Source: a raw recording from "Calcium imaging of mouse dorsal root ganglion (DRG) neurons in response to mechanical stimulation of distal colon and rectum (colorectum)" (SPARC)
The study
The authors image mouse dorsal root ganglia (DRG), ex vivo but still connected to the colorectum, to characterise afferent responses to mechanical and chemical stimuli and locate these neurons in thoracolumbar and lumbosacral ganglia.

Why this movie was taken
It is one of many routine recordings, not chosen for what it shows, and may be uneventful. S1 DRG, male mouse, 14.5 weeks, saline group. The file name indicates mucosal shear (fluid flow along the colorectal lining; 20-30 ml/min in the record). VGLUT2 sensory neurons express GCaMP6f (brighter when calcium rises); only a small share of a ganglion's neurons serve the colon. Widefield. Top: fluorescence, reduced in size. Bottom: same field, aligned, each spot's rise over baseline relative to its surroundings (black none, white 5%), lightly smoothed in space and time. It hides field-wide changes; focus shifts, movement or debris can light it up, and rings or crescents on tissue shifts are probably dust. 172 frames, one in 11 of 1888, so brief events can be missed. No time stamps (complete recordings in this series last about 30-35 s); stimulus onset and scale unknown.

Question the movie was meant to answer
Do any neurons in this ganglion change calcium during mucosal shear, and if so which, when and how?

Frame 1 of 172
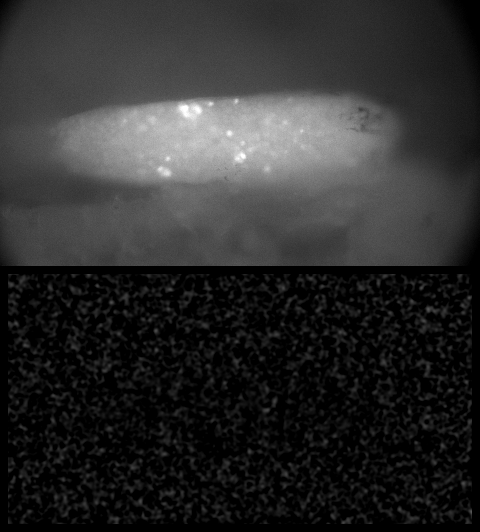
The S1 dorsal root ganglion holds the cell bodies of sensory neurons whose axons reach peripheral targets, including the colorectum, and project centrally into the spinal cord. When flow shears the colorectal lining, mechanically gated channels in the endings of sensitive afferents can depolarise them, either directly or with help from signals released by the epithelium. Spikes that travel up the axon and invade the soma open voltage-gated calcium channels, and GCaMP6f reports the calcium entry as a fast brightening that, in DRG somata, usually fades within one to two seconds once firing stops (PMC6513768). A shear response should therefore appear as one or a few cell-sized flashes, since few neurons here serve the colon.

At this moment the ganglion appears quiet: no soma stands out in the rise-over-baseline map, which shows only fine noise spread across tissue and background alike. A minority of somata are already bright, clustered along one long edge, near the opposite edge and in the middle of the ganglion. Because they are not rising, their brightness is not evidence of firing; it probably reflects strong GCaMP expression, a superficial position, or raised resting calcium in stressed cells. The diffuse glow around them probably combines deeper, out-of-focus neurons with tissue autofluorescence.

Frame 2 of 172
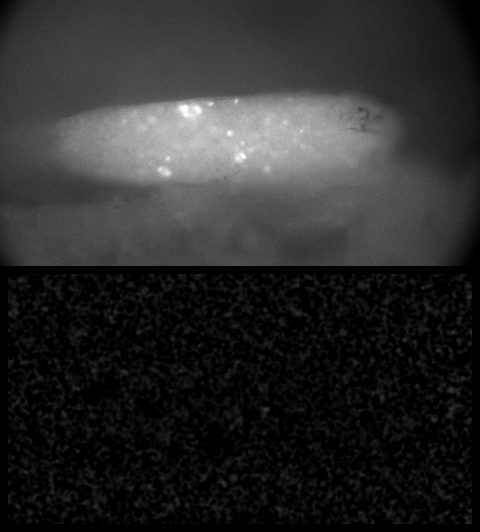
The ganglion stays at rest over this short interval, with no neuron showing a calcium rise that would indicate a burst of spikes reaching its soma. The already bright somata keep the same brightness and arrangement, which fits stable resting fluorescence better than ongoing bursts.

One faint patch near the middle of the ganglion, beside the central bright cluster, persists from the previous frame while the surrounding speckle weakens. It is far below the 5% ceiling, has no clear cell outline and is not growing, so it is not yet evidence of a responding neuron. It could be a weak residual signal in a deeper cell, or just noise or slight movement near bright cells.

The silence does not show that these afferents are insensitive to shear, because flow may not have started. In well-focused somata of this preparation a single spike usually adds more than 3% to the fluorescence (PMC6513768), so sharp superficial cells are probably truly silent, while deep, blurred or weakly expressing cells could fire unseen.

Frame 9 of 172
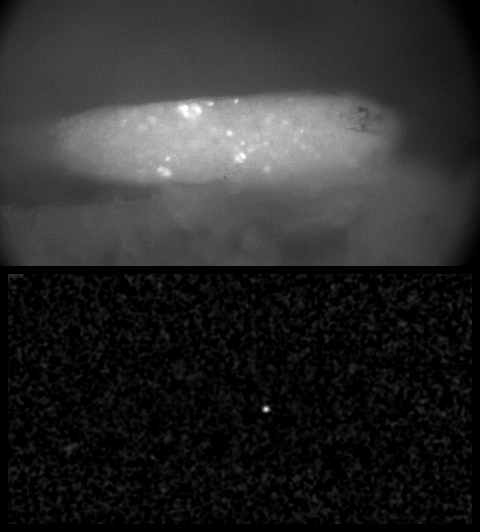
One neuron in the middle of the ganglion, a short distance from the central bright cluster on the side away from the tapered end, now raises its calcium, most likely because spikes are invading its soma. Its GCaMP6f signal is near noise at frames 5-6, appears weakly at frame 7 and climbs through frames 8 and 9 to about four fifths of the 5% ceiling. At the series' usual recording length most of the rise takes only 0.2-0.4 s. A single spike in this preparation usually adds more than 3% (PMC6513768), so one spike or a few in quick succession would be enough. The spot is compact, round and fixed, and brighter neighbours stay dark in the map, which argues against tissue movement.

The faint patch noted earlier lies at this same place and faded steadily over frames 1-5, so it was probably residual calcium in this neuron rather than noise. That hints at a spike before the recording began, so the cell may fire spontaneously; without a known flow onset, shear cannot be credited. No other neuron clearly joins it.

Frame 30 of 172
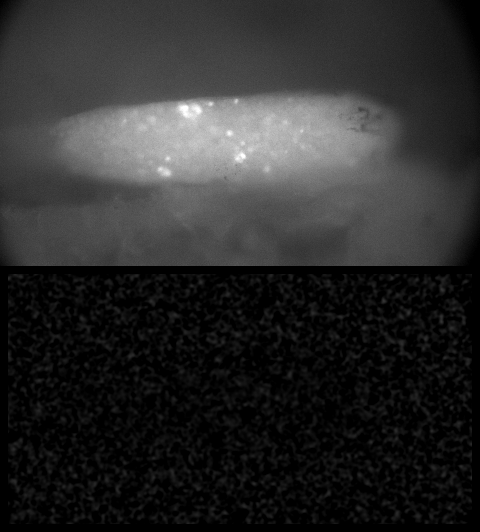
The active neuron stops firing and clears its calcium, and the ganglion returns to rest. Its GCaMP6f signal falls to just under half of the frame 9 level by frame 13 and to about a third at frame 16, and a faint tail sinks into the noise between frames 19 and 25, two to three seconds after the peak at the series' usual recording length. A fast early fall with a fading tail fits a single brief event ending, after which pumps, exchangers and stores probably remove the calcium while GCaMP6f's own unbinding adds some delay.

No second rise appears in this neuron through frame 30, so sustained firing is unlikely. If shear was already flowing, this cell would have responded only transiently, as rapidly adapting afferents do; a spontaneous event remains equally possible. Recurrence, or its timing against a known flow onset, would help separate these.

A second, much weaker spot flickers at frames 12-14 between the central bright cluster and the nearer ganglion edge. It is too faint and brief to call a neuron. The bright clusters stay unchanged, which further supports stable resting fluorescence there.

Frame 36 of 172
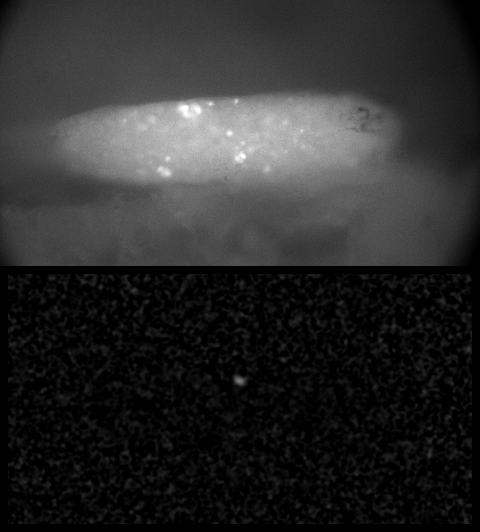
A different neuron now begins to fire. Its soma lies between the central bright cluster and the long bright edge, several soma widths from the cell that flashed around frame 9, and that early cell stays silent. Counting the early cell separately, this is called the first neuron from here on. Its GCaMP6f signal is near noise at frame 30, emerges at 31, peaks around 32-33 and fades by 35 to about half that peak. It then climbs again within one frame step, to nearly half the map's 5% ceiling at frame 36. Two calcium entries less than a second apart fit separate spikes or short spike groups, with partial clearance between them. The spot is compact, stays in place and repeats, which argues against drift. It is broader than the early cell's spot, with nearly three times the area at half height, so this is probably a larger or more blurred soma.

Two mid-ganglion cells have now fired at separate times. Irregular spontaneous firing is plausible, but uneven flow or gut movement could also drive them, so shear still cannot be credited. The weak spot seen at frames 12-14 flickers again at 32-34 in the same place, hinting at a third, barely visible cell.

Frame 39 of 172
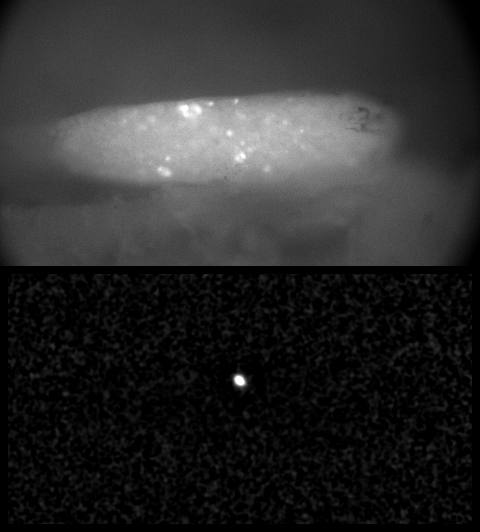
The first neuron fires more intensely, adding calcium faster than its soma can clear it. Its GCaMP6f signal climbs at every step, from nearly half the 5% ceiling at frame 36 to saturation by 38, and the underlying fluorescence is still rising, to about 11% above its surroundings, at 39. At the series' usual recording length this takes about half a second. Because the brief rise at frames 32-33 fell away within a few frames, this continued climb points to a train of spikes rather than one spike, though time smoothing stretches it. The spot's apparent growth in the map reflects a stronger signal rather than a swelling cell.

No other neuron clearly joins in, although a soma beside the central bright cluster lifts barely above the noise from about frame 38. Activity confined largely to one cell fits that afferent's own drive better than ganglion-wide excitation or movement. Weak events building into a burst could mean growing mechanical drive or irregular spontaneous firing; without a flow onset, these remain unresolved.

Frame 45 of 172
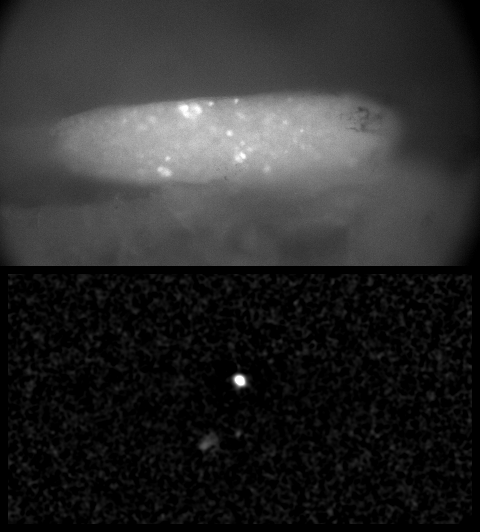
The first neuron keeps firing, holding its somatic calcium high instead of clearing it. Its GCaMP6f signal stays clipped at the 5% ceiling from frame 39 to 45, just over a second at the series' usual length, and beneath the clipping the fluorescence holds at about 11-13% above its surroundings. The same cell's brief event at 32-33 lost half its signal within three frames, so continuing spikes explain this plateau better than slow decay. This burst is stronger and longer than the brief events before it, which fits growing or maintained drive, but an intense spontaneous burst remains possible.

A second signal emerges near the opposite edge of the ganglion, faint at frame 40 and strengthening through 45, still well below the ceiling. It is broad but stays in one place, while the rest of that edge does not brighten and the ganglion shifts very little. A deeper, blurred neuron, or several, loading calcium is therefore more likely than movement.

A fainter, smaller spot beside it appears at frames 44-45, where weak flickers came at 12-14 and 32-34. Repetition at one place makes it probably a weakly visible neuron firing isolated spikes.

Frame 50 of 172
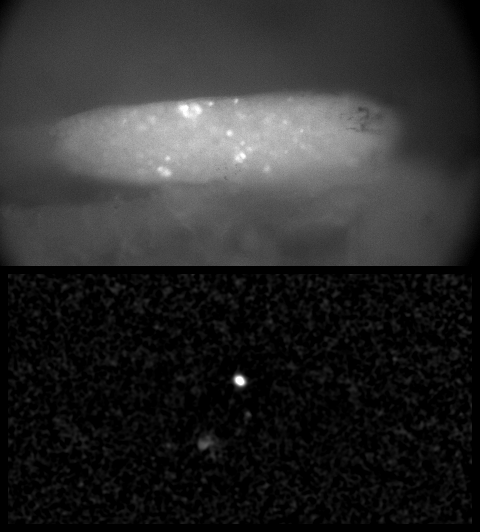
The first neuron keeps its calcium high, probably because spikes still reach its soma, and its firing then starts to ease. Its GCaMP6f signal stays clipped at 5% through frame 50, more than two seconds after it first saturated at the series' usual length. Beneath the clipping the fluorescence peaks at about 14% around frames 47-48 and falls to about 11% by 50, as the saturated core narrows, so clearance is beginning to outpace entry. Such prolonged activity suits maintained drive, but spontaneous firing is not excluded.

The broad signal near the opposite edge reaches a plateau at a modest level and keeps the same place and outline apart from noise. That fits a deep, blurred neuron holding its calcium raised better than tissue movement, though no sharp soma can be made out.

The fainter spot beside it fades by frame 47, as expected of an isolated spike being cleared. A third weak signal strengthens beside the central bright cluster over 48-50. It sits where a slight rise came at about frame 38, so a neuron there may be starting to fire, though it is still only about a quarter of the ceiling.

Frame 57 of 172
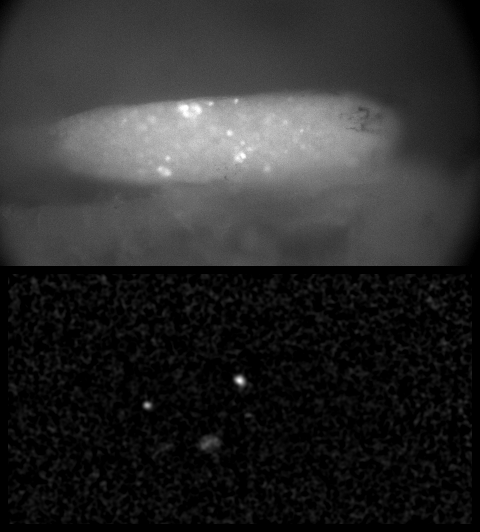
A second neuron begins firing as the first winds down. It lies away from the bright clusters, in the half of the ganglion that tapers to a narrow end. Its GCaMP6f signal emerges faintly at frame 52, holds to 54 and strengthens through 57 to more than half the 5% ceiling. This compact, fixed spot fits a soma loading calcium better than movement, and since one spike here usually adds more than 3% (PMC6513768), a few spikes would suffice.

The first neuron loses about half its calcium signal between frames 48 and 52, then holds at roughly 6-8% above its surroundings before sinking to just under the ceiling at 57. A sharp fall followed by a shelf suggests that its firing slowed abruptly and went on at a lower rate. Staggered activity could reflect two endings with different thresholds or exposure to flow, or independent spontaneous firing.

The neuron beside the central cluster climbs to about two fifths of the ceiling at 54 and partly fades by 57, so it is weakly active and began before the second. The broad edge signal holds steady in one place, still favouring a deep, blurred source.

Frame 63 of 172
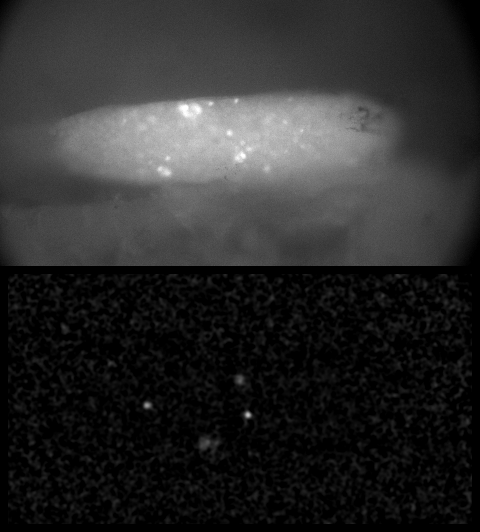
A third neuron, beside the central bright cluster, now fires strongly. Its GCaMP6f signal stays weak through frame 61, then climbs over 62-63 to well above half the 5% ceiling, in roughly 0.4 s at the series' usual length. A compact spot brightening in place fits several spikes loading one soma.

The second neuron's calcium halves by frames 60-61 and then recovers by 63. A fall and return within about a second fit widely spaced single spikes or very short groups, each only partly cleared before the next. The first neuron's decline is interrupted by a small rebound at 60-61, probably a few late spikes, before dropping to a dim remnant.

The second and third neurons rise together while the first falls. Shared mechanical drive reaching endings of differing sensitivity could do this, but so could chance overlap of spontaneous bursts. The broad edge signal dims slightly but keeps its place and outline, still favouring a deep, blurred source.

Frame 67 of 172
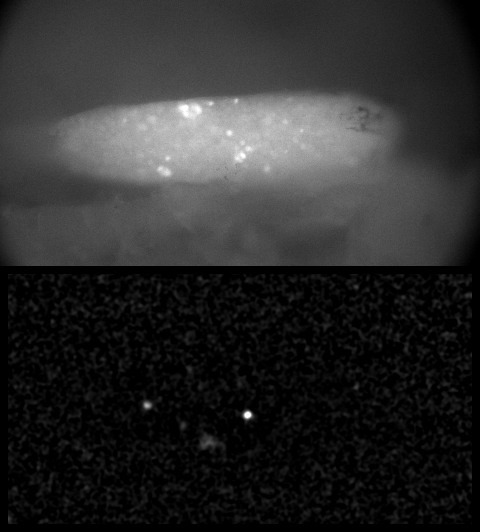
The third neuron, beside the central bright cluster, sustains its burst and now carries the ganglion's strongest signal. Its GCaMP6f climbs to near the 5% ceiling at frame 64, then stays clipped through 67 as the saturated core widens and the underlying fluorescence reaches about 12% above its surroundings. That is about half a second at the series' usual length, so spikes are probably still adding calcium faster than the soma removes it.

The first neuron clears its last calcium, sinking almost to noise by 66-67, so its long burst has ended. The second dims at 64-65 and by 67 rises past its frame 63 level to nearly two thirds of the ceiling, which again fits spikes about a second apart. A falling, a sustained and a fluctuating cell over one interval argue against a single field-wide artefact. They could be afferents adapting differently to shared shear, or independent spontaneous firing.

The broad edge signal persists in place without a sharp soma. A faint spot between it and the second neuron appears at 65-67, too weak and brief to call a fourth responder.

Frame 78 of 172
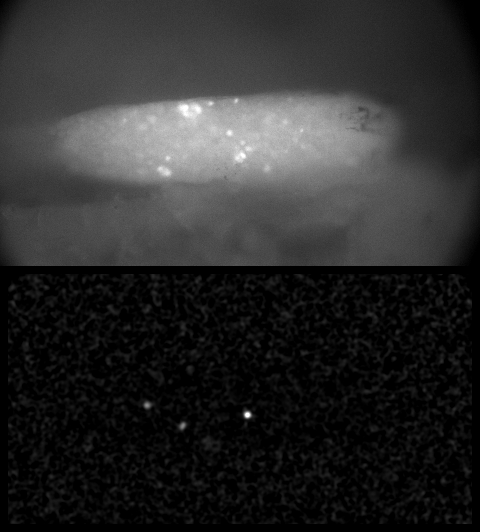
A fourth neuron probably begins firing while the third sustains its long burst. It lies between the second neuron and the broad edge signal, where I saw a spot at 65-67 too weak to count. Its GCaMP6f signal flickers near noise, returns weakly at 71-73, is absent at 76, then appears by 78 as a compact spot at about half the 5% ceiling. Recurrence at one place favours a soma receiving a few spikes, though this rise still needs to persist.

The third neuron stays clipped for about two more seconds at the series' usual length, but beneath the clipping its fluorescence eases from about 12% to 9% by 78 as its core narrows. Its spiking is maintained and starting to slow. The second dips around 73-74 and recovers by 76-77, consistent with sparse spikes; the first shows no new burst.

The broad edge signal falls to about half over 67-75 without moving, as calcium clearing in a blurred deep cell would. Successive recruitment could reflect shared shear reaching different endings, but independent spontaneous firing remains possible.

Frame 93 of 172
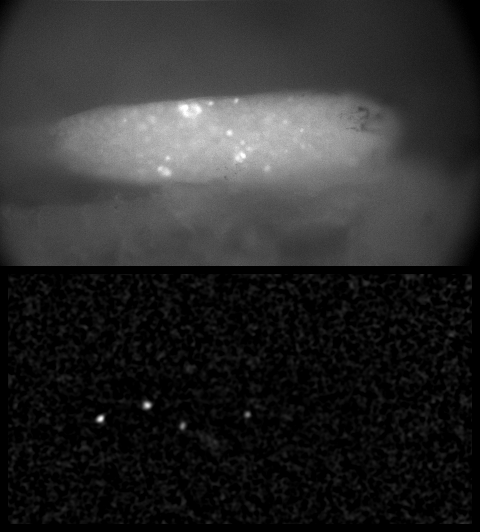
A fifth neuron starts firing, farther toward the ganglion's tapered end than the second, as the third winds down. Its GCaMP6f signal is barely above noise at frame 88, clear by 91 and near the 5% ceiling by 93, within roughly a second at the series' usual length. Such a compact, steep rise fits a train of spikes loading one soma.

The third neuron dips just below the ceiling around 80-83, rebounds by 86 with what is probably a renewed group of spikes, then falls to about half the ceiling by 93. Half the signal goes in the last three frames, so spiking has probably stopped or thinned sharply after a burst of over five seconds.

The fourth is now confirmed as a neuron: its signal persists, dipping around 82-85 and recovering by 88, which fits sparse spikes. The second also fluctuates, then strengthens over 91-93.

These opposing changes argue against movement. Staggered recruitment could reflect shear reaching endings with different thresholds, but independent spontaneous firing remains possible. The broad edge signal stays dim, still without forming a soma.

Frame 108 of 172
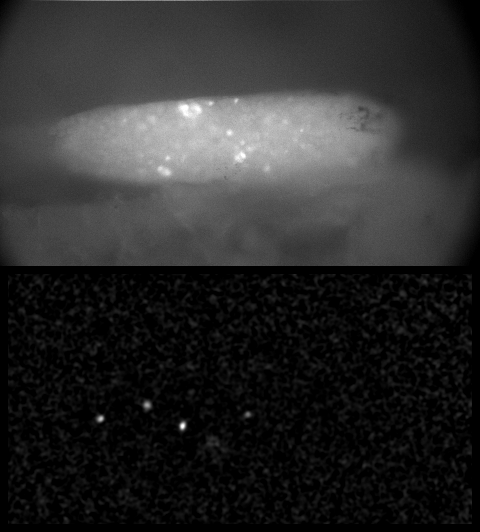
The fourth neuron now fires hardest as the fifth eases. The fourth's GCaMP6f signal holds at about half the ceiling through frame 97, climbs from 98 and nears the 5% ceiling by 107-108. This gradual build over about two seconds at the series' usual length fits rising spike frequency rather than one abrupt burst. The fifth peaks at about 10% above its surroundings around frame 100, falls to well over half the ceiling by 105 and then levels off with a small rebound, so its firing has probably thinned without stopping.

The third neuron keeps a low, wavering signal for nearly three seconds, with a bump at 102-103, so its drive weakened rather than ended, as I had allowed. The second peaks at 97 and 102, sinks to about a third of the ceiling at 105 and recovers by 108, again suggesting sparse spikes roughly a second apart.

No new neuron joins. Four cells active together suit a lasting shared drive such as shear, but their differing timing also fits independent firing. The broad edge signal remains faint in the same area, consistent with a deep, blurred neuron.

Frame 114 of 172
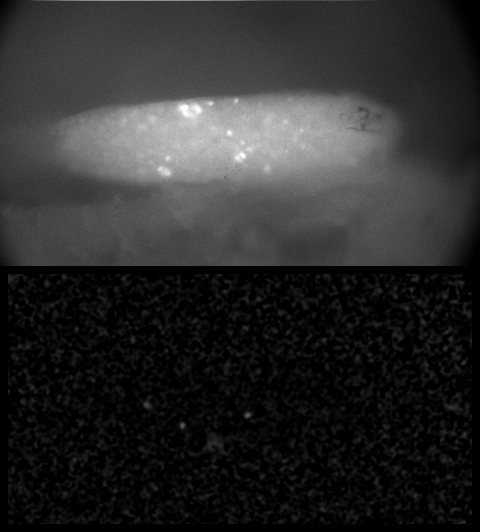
Three neurons now wind down together, as calcium clearance outpaces whatever firing remains. The fifth neuron, nearest the tapered end, loses its GCaMP6f signal steadily and reaches noise by about 113, roughly a second at the series' usual length, so its thinned firing has probably stopped. The fourth falls from near the 5% ceiling to about a third of it by 114, and the second fades to a dim remnant at 113-114. These smooth declines, without a clear rebound, resemble clearance after spiking ends or becomes sparse.

The third neuron keeps its modest signal through 113 and only begins to fall at 114, so a general loss of focus is unlikely. It probably still received occasional spikes.

This is the clearest shared change so far. Weakening or ending shear could withdraw drive from several endings at once, and so could adaptation, but chance overlap of separate bursts remains possible. The broad edge signal persists without a sharp soma, consistent with blurred deeper cells.

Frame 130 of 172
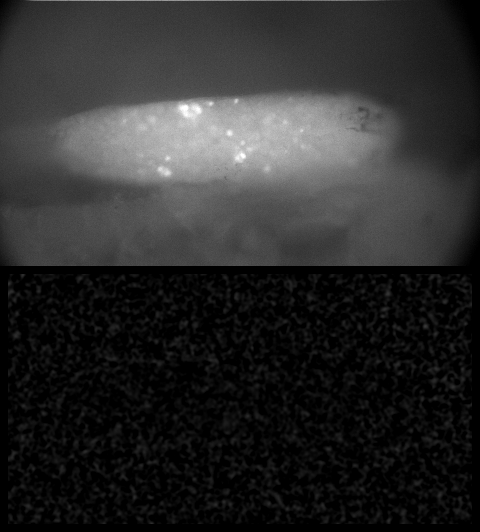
The ganglion falls quiet as its last active neurons fire briefly and then stop. The second neuron rebounds to about half the 5% ceiling at frame 116, sinks into the noise by 122, then fires again at 125-127 before nearly clearing by 130. Each event rises within two frames and clears in about a second at the series' usual length. Single spikes usually add more than 3% here and fade in one to two seconds (PMC6513768), so isolated spikes or pairs are enough. The third neuron, beside the central cluster, drops out by 117, returns weakly at 118-120 and afterwards only flickers at the noise level. The fourth is almost gone by 117 and does not return.

The second neuron's rebounds weaken my reading of a synchronous wind-down: these cells stop at different times over about three seconds at the series' usual length. Fading drive from shear, adaptation or independent bursts ending could all do this. The bright somata stay sharp, so defocus is unlikely. The broad edge signal also fades by 130, still without forming a soma.

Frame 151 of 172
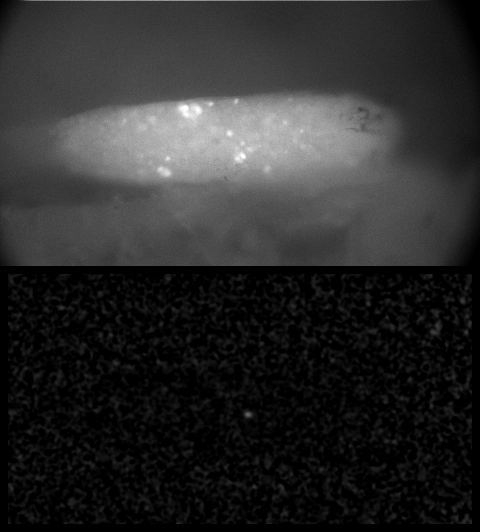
Two neurons fire again after a quiet spell, so the earlier silence was a pause and not the end of activity. No soma rises clearly through frame 137. The second neuron, in the tapering half, then lifts at 139-140 to over a third of the 5% ceiling, partly clears by 143, peaks again more strongly at 146-147 and is back to noise by 151. Each rise takes about two frames and decays in under a second at the series' usual length, so each may be a single spike or a close pair.

By 151 the third neuron, beside the central bright cluster, rises to somewhat under half the 5% ceiling. These events are far weaker than its long burst.

Such sparse, alternating firing after the main activity could be spontaneous, or reflect residual or uneven mechanical drive. It shows that at least some firing here needs no simultaneous recruitment of other cells. The broad edge signal does not clearly return.

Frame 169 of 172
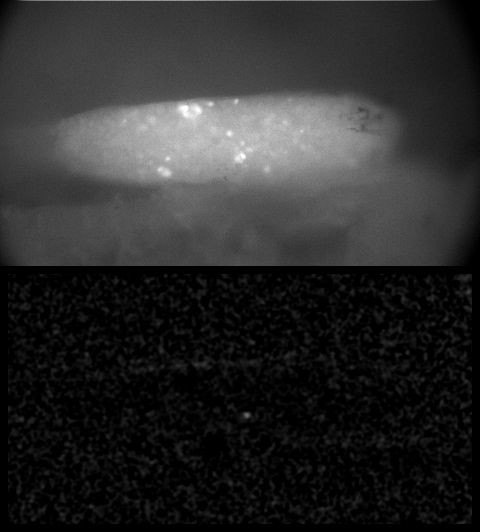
The third neuron, beside the central bright cluster, fires a sustained late burst, so the rise at frame 151 was its onset and not just a sparse, isolated event as I suggested. Its GCaMP6f signal climbs to well over half the 5% ceiling by 154-157, stays high through about 163, then sinks back to roughly its starting level by 169. Calcium held up for some three seconds at the series' usual length fits continuing spikes that then thin out. This burst looks weaker than its earlier clipped one.

A soma in the tapering half, probably the second neuron, signals only around 160, consistent with a few spikes.

A thin, faint band develops along one long edge of the ganglion, most likely slight tissue movement or a focus change, because it follows the margin instead of forming somata. The third neuron rises before the band strengthens and falls while it persists, so movement explains its burst poorly. Renewed or uneven shear could drive it, but so could spontaneous firing.

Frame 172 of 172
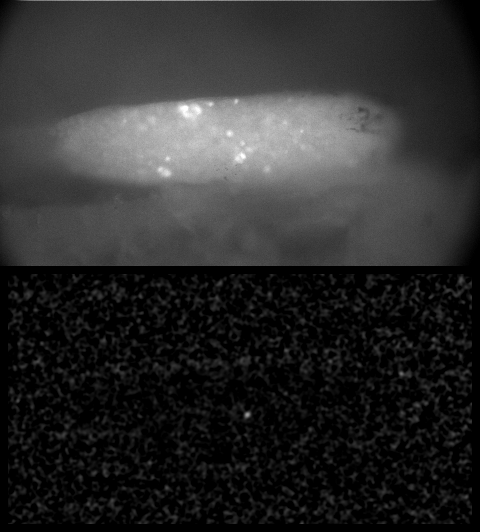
The third neuron, beside the central bright cluster, probably fires a few more spikes as the recording ends, so the decline seen at 169 was a dip rather than the end of its late burst. Its GCaMP6f signal strengthens modestly by 171 and stays up at 172, within about half a second at the series' usual length. The rise is small, and the speckle is stronger in the last frame, so its final height is uncertain. The band along the ganglion's margin holds through 170-171 and eases slightly at 172 while the neuron brightens, again separating tissue movement from this cell's calcium. No other neuron convincingly joins it.

Across the recording, at least six neurons changed calcium: the early cell at frame 9, then five in staggered and sometimes overlapping bursts, several lasting seconds. The mid-recording cluster of activity could reflect shear reaching endings of differing sensitivity, but early and late firing points to some ongoing activity. Without a flow onset, none of these cells can be called shear-responsive.

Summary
The S1 ganglion houses sensory somata whose axons run to peripheral targets including the colorectum. Spikes reaching a soma open calcium channels, GCaMP6f brightens, and clearance dims it when firing thins. In this preparation one spike usually adds more than 3% and fades in one to two seconds (PMC6513768). At the series' usual length, each frame is about 0.2 s.

The ganglion began nearly silent. An early neuron in the middle flashed once around frames 7-16 (1-3 s) and stayed silent. A different mid-ganglion cell, called the first neuron, fired briefly at 31-35, then held a long burst over 36-67 (7-13 s) that reached about 14%. The second, in the tapering half, fired from about 52 to 130, often in separate events about a second apart. The third, beside the central bright cluster, signalled weakly from 49, then burst strongly from 62 to about 90 before a weaker tail. The fourth and fifth were clear from about 78 and 91, and gone by 117 and 113. By 130 (about 25 s) nearly all were quiet. The second then fired sparsely, while the third fired from 151 to the end. The already bright somata showed no clear rises.

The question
The movie answers this partly. At least six neurons raise calcium as compact spots at fixed places: the early cell (frame 9), first (39), second and third (63), fourth (78, 105) and fifth (93). A seventh, faint spot near the central cluster flickers at 13, 33 and 44-45. Their patterns differ: one flash, one long burst after brief events, sparse separate events, strong sustained firing with a late return, and slower rises and falls. Opposite changes in different cells argue against movement or focus.

Whether shear caused any of this is not settled, because flow onset is unmarked. Other recordings of this ganglion help. In another shear recording (lyr2_2) the second to fifth neurons start at about frames 20-29, and their main activity ends by about 110. The activity here from 31 to 117 fits a similar stimulus window, but that is an inference. The second, third and fifth also fire strongly in two recordings probably made during distension, which makes colorectal input to them likely. The early and first neurons stay silent in all four other recordings examined, so the evidence linking them to the gut is weakest. The early flash and the late firing suggest some ongoing activity.

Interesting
1. The first neuron gives the strongest burst, then nothing for over 20 seconds, and does not recur in four other recordings, including one probable distension recording in the same focal layer. It could be a one-off spontaneous burst, or an afferent that adapted or lost its drive. Confidence in the silence is fairly high, because a typical single spike would be visible; confidence in any cause is low. Repeated timed flow steps with nerve-fibre recording would separate these.

2. The neurons start in turn over several seconds: third, second, fourth, fifth. In shear recording lyr2_2 the same four start within about two seconds, in the order third, fifth, second, fourth. The order is not preserved, which argues against fixed thresholds alone; uneven flow between trials or spontaneous firing could explain it. Confidence is moderate, from few trials. Timed repeats and focal probing could map each receptive field.

3. A broad signal near one ganglion edge rises at about frames 39-50, keeps its place and outline to about 68, then fades by 130. The ganglion drifts too little and too slowly to explain it, and a similar patch rises with the other neurons in lyr2_2. A deep, blurred neuron is the likeliest source, with moderate confidence. Confocal or two-photon imaging, with a calcium-insensitive marker to track movement, would test this.

